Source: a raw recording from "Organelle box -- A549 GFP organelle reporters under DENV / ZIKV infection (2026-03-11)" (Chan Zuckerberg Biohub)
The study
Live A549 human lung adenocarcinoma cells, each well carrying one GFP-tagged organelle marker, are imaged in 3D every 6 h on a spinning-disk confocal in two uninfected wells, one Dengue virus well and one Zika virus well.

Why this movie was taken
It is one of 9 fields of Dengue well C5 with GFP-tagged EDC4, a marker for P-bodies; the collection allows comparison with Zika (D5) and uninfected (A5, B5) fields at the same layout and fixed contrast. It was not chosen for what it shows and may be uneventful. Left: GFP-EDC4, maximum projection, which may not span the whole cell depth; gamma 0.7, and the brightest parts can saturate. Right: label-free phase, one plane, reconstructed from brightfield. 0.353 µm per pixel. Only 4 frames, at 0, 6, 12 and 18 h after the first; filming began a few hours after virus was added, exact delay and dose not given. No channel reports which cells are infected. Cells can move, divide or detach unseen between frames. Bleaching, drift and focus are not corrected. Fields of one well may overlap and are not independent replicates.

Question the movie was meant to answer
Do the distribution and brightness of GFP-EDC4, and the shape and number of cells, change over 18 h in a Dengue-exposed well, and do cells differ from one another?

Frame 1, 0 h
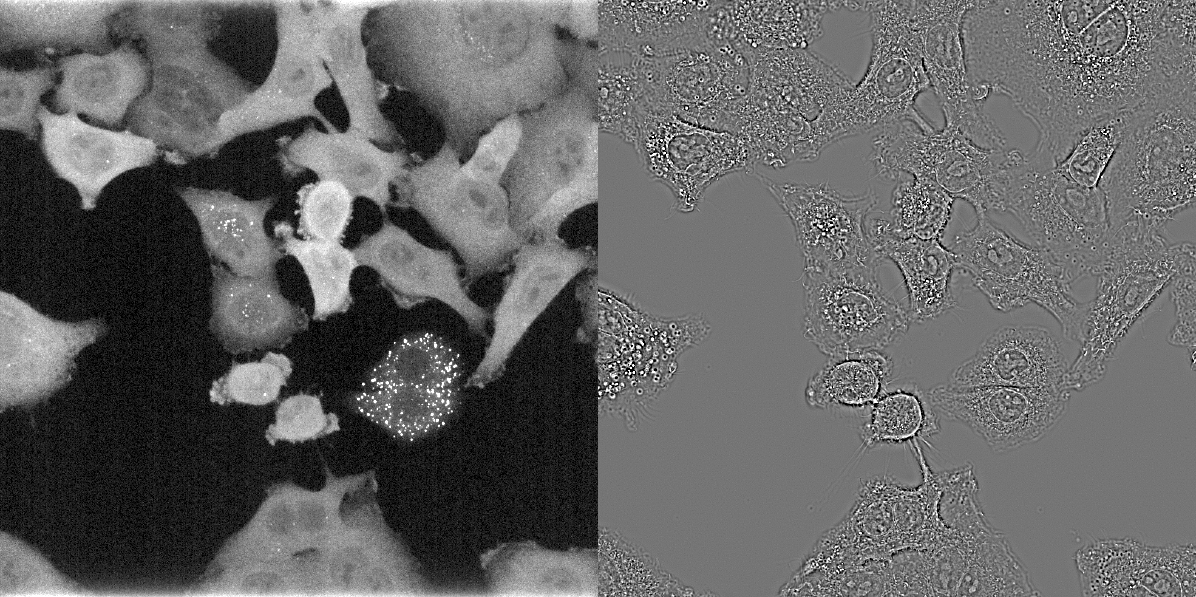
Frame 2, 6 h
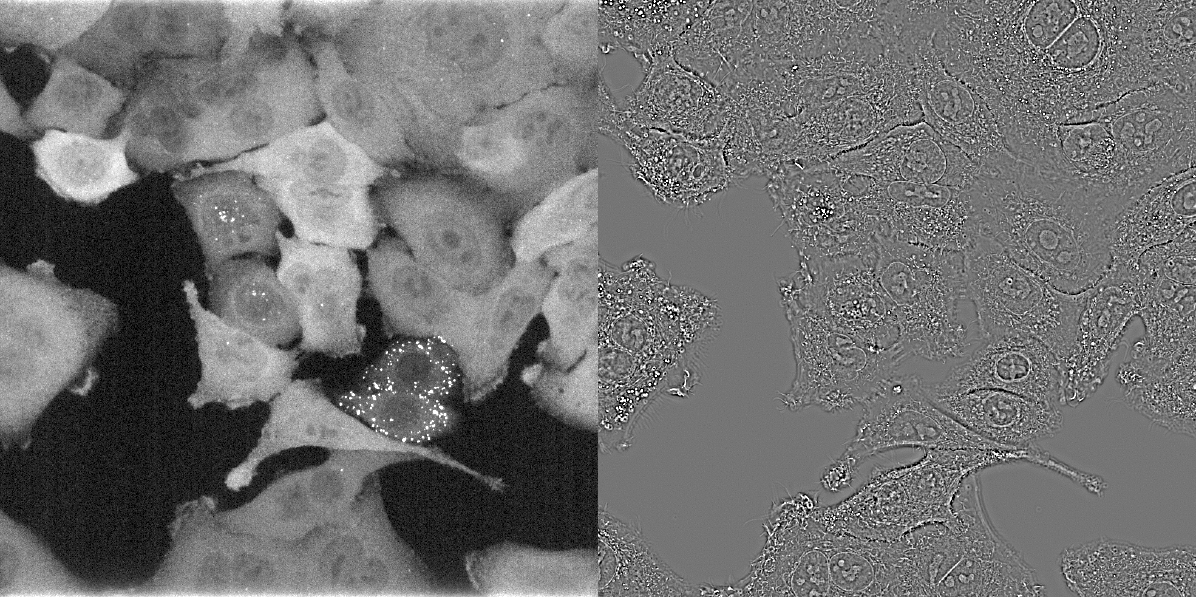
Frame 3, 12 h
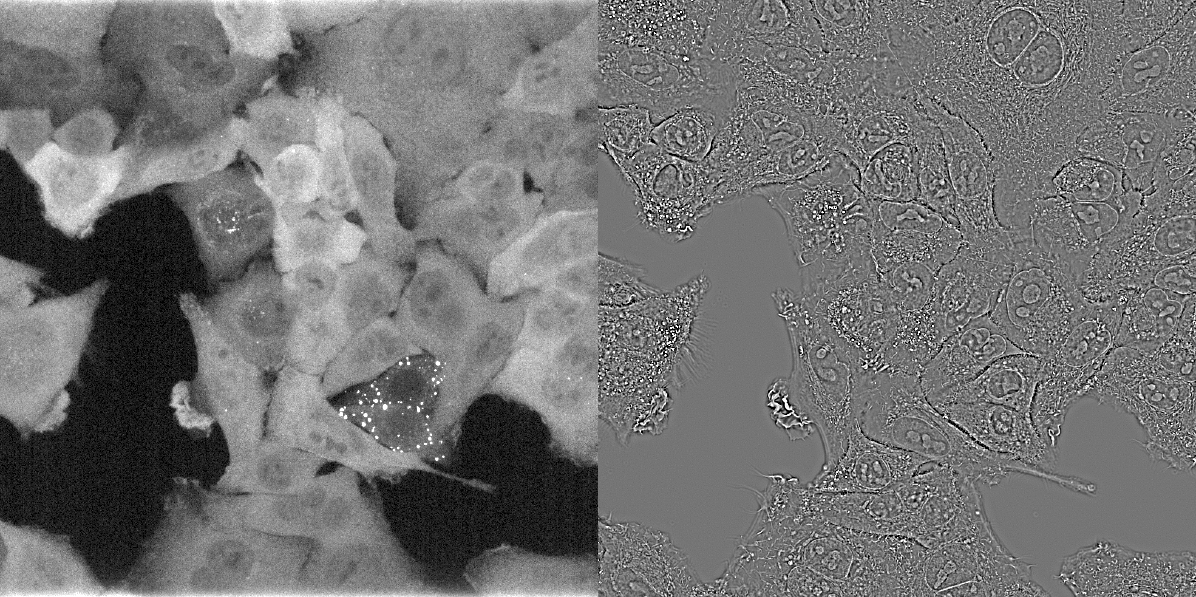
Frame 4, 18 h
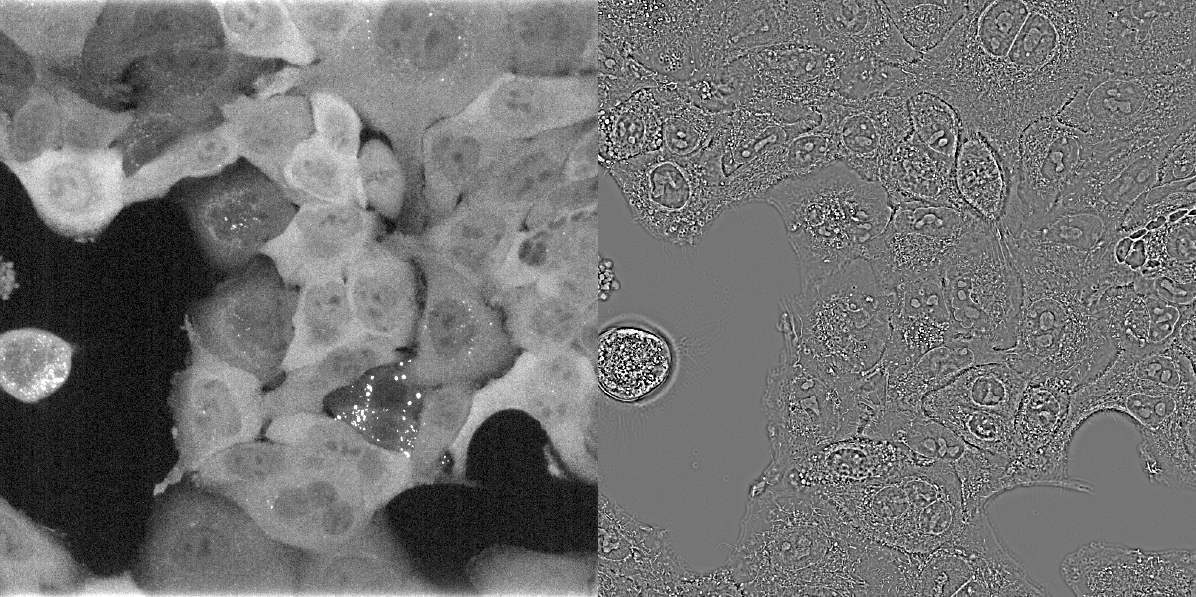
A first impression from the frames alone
Two neighbouring cells hold EDC4 in scores of foci, then lose the small foci while the large ones persist. Seen: at 0 h the pair has about 130 foci in the dimmest cytoplasm nearby. The notes count about 105, 65 and 50 at the later times, and the large foci do not become more numerous. Established: coarsening or fusion alone would roughly conserve condensed material. Inference: the pair entered filming in a high-partitioning state and is relaxing from it by net dissolution or turnover of EDC4. The cause could be an earlier stress, a change in mRNA supply, an abnormal reporter assembly or infection. Because the two cells share the state, it probably arose before or at their last division, or they met the same local trigger. No such cell was found in the four uninfected fields compared, but the state is too rare to link to virus.

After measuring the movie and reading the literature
One foci-packed cell pair loses faint EDC4 specks
In one pair of adjoining cells, out of six movies examined, bright EDC4 specks fell from about 130 to about 43 over 18 hours, mainly because faint specks vanished while the brightest stayed; whether specks merged or dissolved could not be tested, and nothing ties this to virus.

What could not be tested comes first: merging was not seen across 6 h gaps, I did not simulate it, and there are no raw stacks, no second P-body marker and no infection marker. The result is one pair of cells in one of six movies.

In that pair, diffuse GFP-EDC4 is dim and the cytoplasm is packed with bright round foci. Both nuclei remain visible, so the pair is followed throughout. Foci fall 133, 112, 66, 43 in a hand outline, and 78, 65, 36, 37 within 12 µm of the nuclei, where visible area changes little. Losing view of the cell margin therefore does not explain it all, though a brighter neighbour covers part of the lower cell at 18 h.

Many foci are saturated, so I fitted each while ignoring clipped pixels. In five of five fits the faint foci lose 73-80% of summed signal and the 20 brightest lose none. Whether the brightest grow is unsettled: fits give +3 to +30%, but plain apertures show no trend and counts of foci with large thresholded area fall.

The reader inferred net dissolution. Total fitted signal does fall, by 29-49%, and diffuse signal over the whole outline rises, both in its favour. Against it, perinuclear and nuclear signals do not rise, and the first outline includes dim margin. Saturation, crowding and maximum projection hide condensed material most in late frames, so the projection itself could produce part, perhaps much, of the apparent loss of total signal. I cannot decide between merging and dissolution; I lean slightly to merging.

A viral cause has no support. Bright foci also thin in both uninfected fields and two Dengue fields, but late counts there do not exceed noise, one uninfected field first rises, and ZIKV 6 does not thin at all. A weaker foci-rich cell in ZIKV 6 is steady (23, 23, 28, 27). No equally dense pair was seen in the five other movies.

Why neighbours share the state is open. The nearest paper opened found P-body numbers before and after mitosis uncorrelated, which weighs against simple inheritance of foci but not against a shared clone. Flavivirus effects on P-bodies are known, yet this pair cannot be assigned to infection. What is left as new is a description: one A549 pair with over 100 EDC4 foci losing its faint ones over 18 h. Unsaturated 3D stacks would settle whether material is conserved.

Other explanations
1. Net dissolution or turnover, the reader's reading (about 30%, inferred). For: fitted total falls in 5 of 5 fits; whole-outline diffuse signal rises. Against: perinuclear and nuclear signals do not rise; total may be underestimated late.
2. Mostly depth, focus, overlay or projection loss (about 15%). For: outline 1230 to 760 µm2 and a neighbour covers part; one projection of unknown depth. Against: visible near-nuclear area stays 691-800 µm2 while foci fall 78 to 37.
3. Dengue effect (about 5%). Against: thinning in 2 of 2 uninfected fields, one pair, no marker.
4. Autofluorescent granules, abnormal reporter aggregates (about 5%). Phase at foci equals random cytoplasm (116.8 against 116.7 +- 1.2), a weak test without positive control.
Shared state: sisters, clone or local trigger not separable. A second adjoining pair, upper left, also bears foci; counts fall 13 to 6 and 15 to 3 at threshold 0.1.

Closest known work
PMC3534667 (opened passages), the nearest: live GFP-Dcp1a in U2OS; P-bodies dissolve at mitosis and re-form, 4+-2 in G1 and 7+-3 in S/G2 (anti-Hedls, that is EDC4), with no correlation of number before and after mitosis. Same: P-body number changes over hours in single cells. Differs: far fewer foci, no selective loss of faint ones. Left as new: one A549 pair with over 100 foci thinning while the brightest persist.
PMC5309953 (opened passages): A549 with DENV; IRAV puncta become diffuse and join NS3; it cites WNV reducing size and number of P-bodies in HeLa. Differs: infection stained, IRAV/XRN1 followed, not EDC4 over time.
PMC9987799 (opened passages): EDC4 domains and partners; no time course in the passages.
PMC10978804 (abstract only): DDX6 and P-body assembly.
Searches 22-25, 28-30, 34-36 found no paper showing this change; several returned mostly unrelated papers, so absence is weak.

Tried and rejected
Local 21-pixel median background was biased by dense clusters, so near-nuclear counts and censored fits were added. Total signal in the outline (2216, 2476, 2316, 1533) was not used for conservation because area changes and the projection is a maximum. An upper/lower cell split disagreed between methods. Low-threshold field counts were noise-dominated. Two more movies were refused, so the reader's four-field negative was checked in two uninfected fields. My earlier wording 'brightest become brighter' was withdrawn: fits favour it, apertures and areas do not. The rise in whole-outline diffuse signal, left out before, is now reported.

